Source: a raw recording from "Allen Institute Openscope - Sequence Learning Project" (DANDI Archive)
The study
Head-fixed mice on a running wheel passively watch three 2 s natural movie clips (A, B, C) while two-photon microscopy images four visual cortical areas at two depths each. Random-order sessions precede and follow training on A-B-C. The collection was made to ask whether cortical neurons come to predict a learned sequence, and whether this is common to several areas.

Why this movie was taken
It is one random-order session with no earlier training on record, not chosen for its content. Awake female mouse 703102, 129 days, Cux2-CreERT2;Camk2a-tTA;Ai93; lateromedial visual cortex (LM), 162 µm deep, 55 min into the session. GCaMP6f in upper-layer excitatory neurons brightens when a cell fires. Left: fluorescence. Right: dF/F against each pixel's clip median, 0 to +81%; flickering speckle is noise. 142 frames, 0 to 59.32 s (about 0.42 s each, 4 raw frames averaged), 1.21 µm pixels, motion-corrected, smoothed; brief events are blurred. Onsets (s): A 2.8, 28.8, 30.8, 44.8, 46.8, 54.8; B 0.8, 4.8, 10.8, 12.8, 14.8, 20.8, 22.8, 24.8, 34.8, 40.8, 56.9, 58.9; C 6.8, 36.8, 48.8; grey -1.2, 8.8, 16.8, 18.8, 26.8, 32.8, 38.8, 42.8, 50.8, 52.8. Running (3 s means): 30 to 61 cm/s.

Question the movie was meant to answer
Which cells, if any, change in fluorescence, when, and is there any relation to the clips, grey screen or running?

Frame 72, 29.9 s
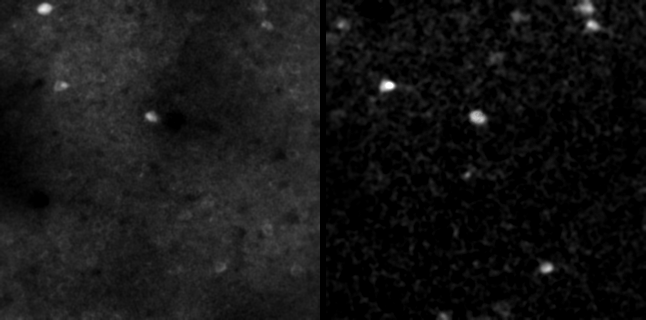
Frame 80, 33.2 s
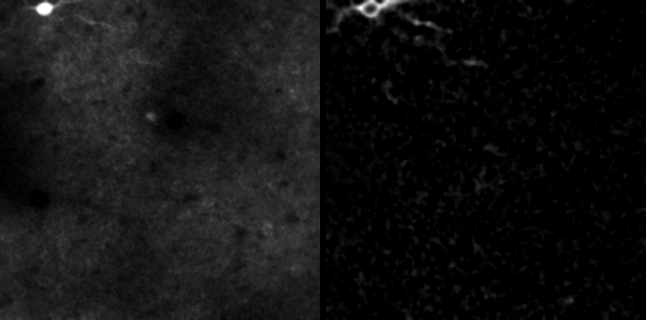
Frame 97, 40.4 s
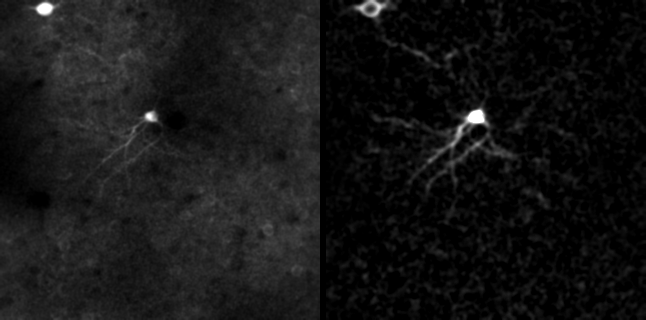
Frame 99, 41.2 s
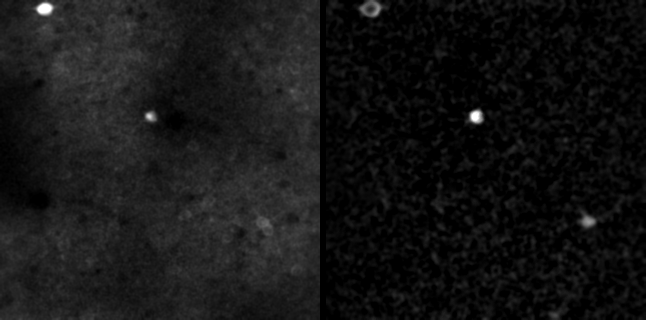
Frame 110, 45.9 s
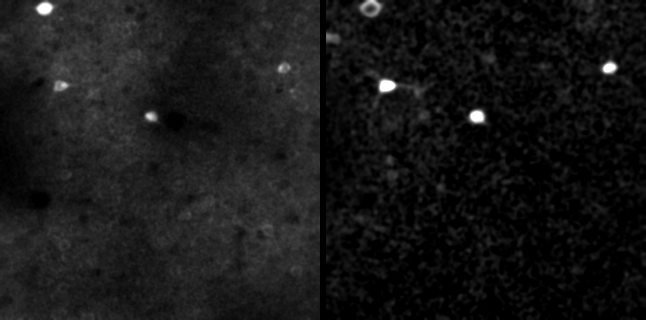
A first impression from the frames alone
The most reliable A neuron lights its dendrites when A follows grey, but apparently not when A follows A. The soma fires on every A, but the forked process does not. The Y is clear at 45.4-45.9 s and again in the same place at 55.5 s, with a faint trace at 29.9 s. All three of these A clips follow grey. At matching phases in A-after-A (32.0, 47.5 and 48.0 s) the soma is at or near saturation, yet I see no Y. This could be stimulus-specific adaptation, visible as fewer backpropagating spikes or less dendritic calcium entry while somatic dF/F is clipped. The notes call this cell unfailing, so a hidden dependence on history would change that reading. Limits: only five A clips are compared here, soma dF/F is clipped, and the dendrite may simply cross detection on larger responses.

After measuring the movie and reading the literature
Dendrite lights when A repeats; dimming not shown
A nerve cell's branch seemed to light up only when a film clip followed a blank screen, but in-between frames show it also lights in both immediate repeats, clearly in one and weakly in the other, while the cell body is still brightening.

What cannot be tested comes first: the unaveraged session, with all A trials sorted by the preceding clip, is not available, so dependence on history is judged on 6 A trials of one cell (3 after grey, 2 after A, 1 after B).

The reader saw a real forked process, but the contrast drawn from it fails. The still sheets skipped 31.55 s (frame 76). There, during A directly after A, the stem and lower arm are plain. The second repeat, frame 114, is weaker: its whole-Y signal exceeds the ROI null (z 3.7) but its stem does not (z 0.6), and it barely passes an after-grey template (0.28; quiet maximum 0.27). Mean peaks are 0.081 in both contexts; over rising frames the difference is +0.011 with noise SE 0.012.

Excerpting and averaging explain the impression. Four raw frames make one 0.42 s frame, and the reader's stills at 32.0 and 48.0 s fall just after the soma stopped rising. Y averages 0.072 on rising frames and 0.008 on flat or falling ones; at matched soma brightness the seven rising frames are 0.039-0.103 and those two are 0.026 and 0.007. Right-panel clipping hid the soma's time course; the left panel is not saturated here.

Three of three cells measured in this movie show dendrites that light with the soma's rise and fade before it. The cause, faster dendritic decay, is inferred. It is published for layer 5 neurons in V1 (PMC6974354) and recognised as an analysis bias (PMC6821494).

Against this reading: trial-summed Y is lower in 2 of 2 repeats than in all 4 other trials, and residuals after allowing for the soma are negative only there. Rank tests on so few trials cannot reach significance, and the size depends on assumed decay. The arms also light singly with the soma quiet (lower at frame 18, upper at frame 29), so an arm may cross from elsewhere.

Five days later the same soma still responds in A clips; its largest response is A-after-A, one trial against somatic adaptation, after training. The Y is not reliably detected then.

The record does not mention dendrites, and no paper from this dandiset was found. The ordinary reading stands: the dendrite follows the soma's rise, and absence after A is not supported.

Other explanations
1. Dendritic signal absent after A (adaptation as proposed): came out against, with signal in 2 of 2 repeats and equal mean peaks. Soma peaks after A (1.01, 0.97) lie within the after-grey range (0.96-1.54). About 2%.
2. Briefer or smaller total dendritic signal after A: not excluded. Sums are lower in 2 of 2 repeats than in all 4 others, but exact rank p cannot go below 0.1 (2 against 3 grey) or 0.067 (2 against 4), and the residual depends on assumed soma decay. Two rising frames after grey against one after A could come from timing or binning. About 8%.
3. Some or all of the Y is another process: the 8 highest Y frames are all in A trials, but the lower arm at frame 18 and the upper arm at frame 29 light with the soma quiet, and the upper arm is weak at 76 and 110. Could hold for one arm; about 10-15%, and compatible with the best explanation.
4. In-plane motion or repeated frames: shifts 0.1 px or less at 8 key frames, none duplicated. Axial motion not testable. About 2%.
5. Running: 51-61 cm/s in all 3 s bins from 27 to 57 s (metadata), covering the five A clips the reader compared. Not a likely cause.

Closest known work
Nearest: PMC6974354 (opened at passages): soma and dendrite GCaMP6 imaging in awake mouse V1; rise and decay slower in soma than dendrites; coupling not altered by visual stimulation or locomotion. Same: kinetics and coupling. Differs: layer 5 apical dendrites, V1, no clip-history test. Left as new: nothing established; only an untested hint about total signal on repeats.
PMC6821494 (opened at passages): GCaMP6f, Ai93, L2/3 and L5 motor cortex; soma-dendrite decay differences must be allowed for. Same pitfall; different area and task.
PMC2034355 (opened at passages): dendritic spike-evoked signal decays in about 200 ms, synthetic dye, slices; spines against dendrites, not soma.
PMC6971207 (abstract opening only): opposing somatic and dendritic plasticity in V1 over days, gratings.
PMC10849505 (abstract opening only): sequence learning, V1 L2/3.

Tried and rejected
Clipping (left panel unclipped at this soma); motion and duplicates (none at key frames); random-position, rotated ROIs; leave-one-trial-out templates (A-after-A 0.44 and 0.28; quiet maxima 0.23 and 0.25; second rising frames 72 and 134 only equal or fall below their quiet maximum); soma-deconvolved regression at three decays; separate segments. The Y was traced by hand with the frames in view, not blind; the after-grey template is the independent check. One local background artefact: Y falls to -0.093 at frame 20, probably a flanking cell active then. In the later movie the Y template gives 0.20 and 0.16 at the two largest responses against a clip maximum of 0.21 at an unrelated frame: not detected, with smaller soma responses (0.70, 0.56).

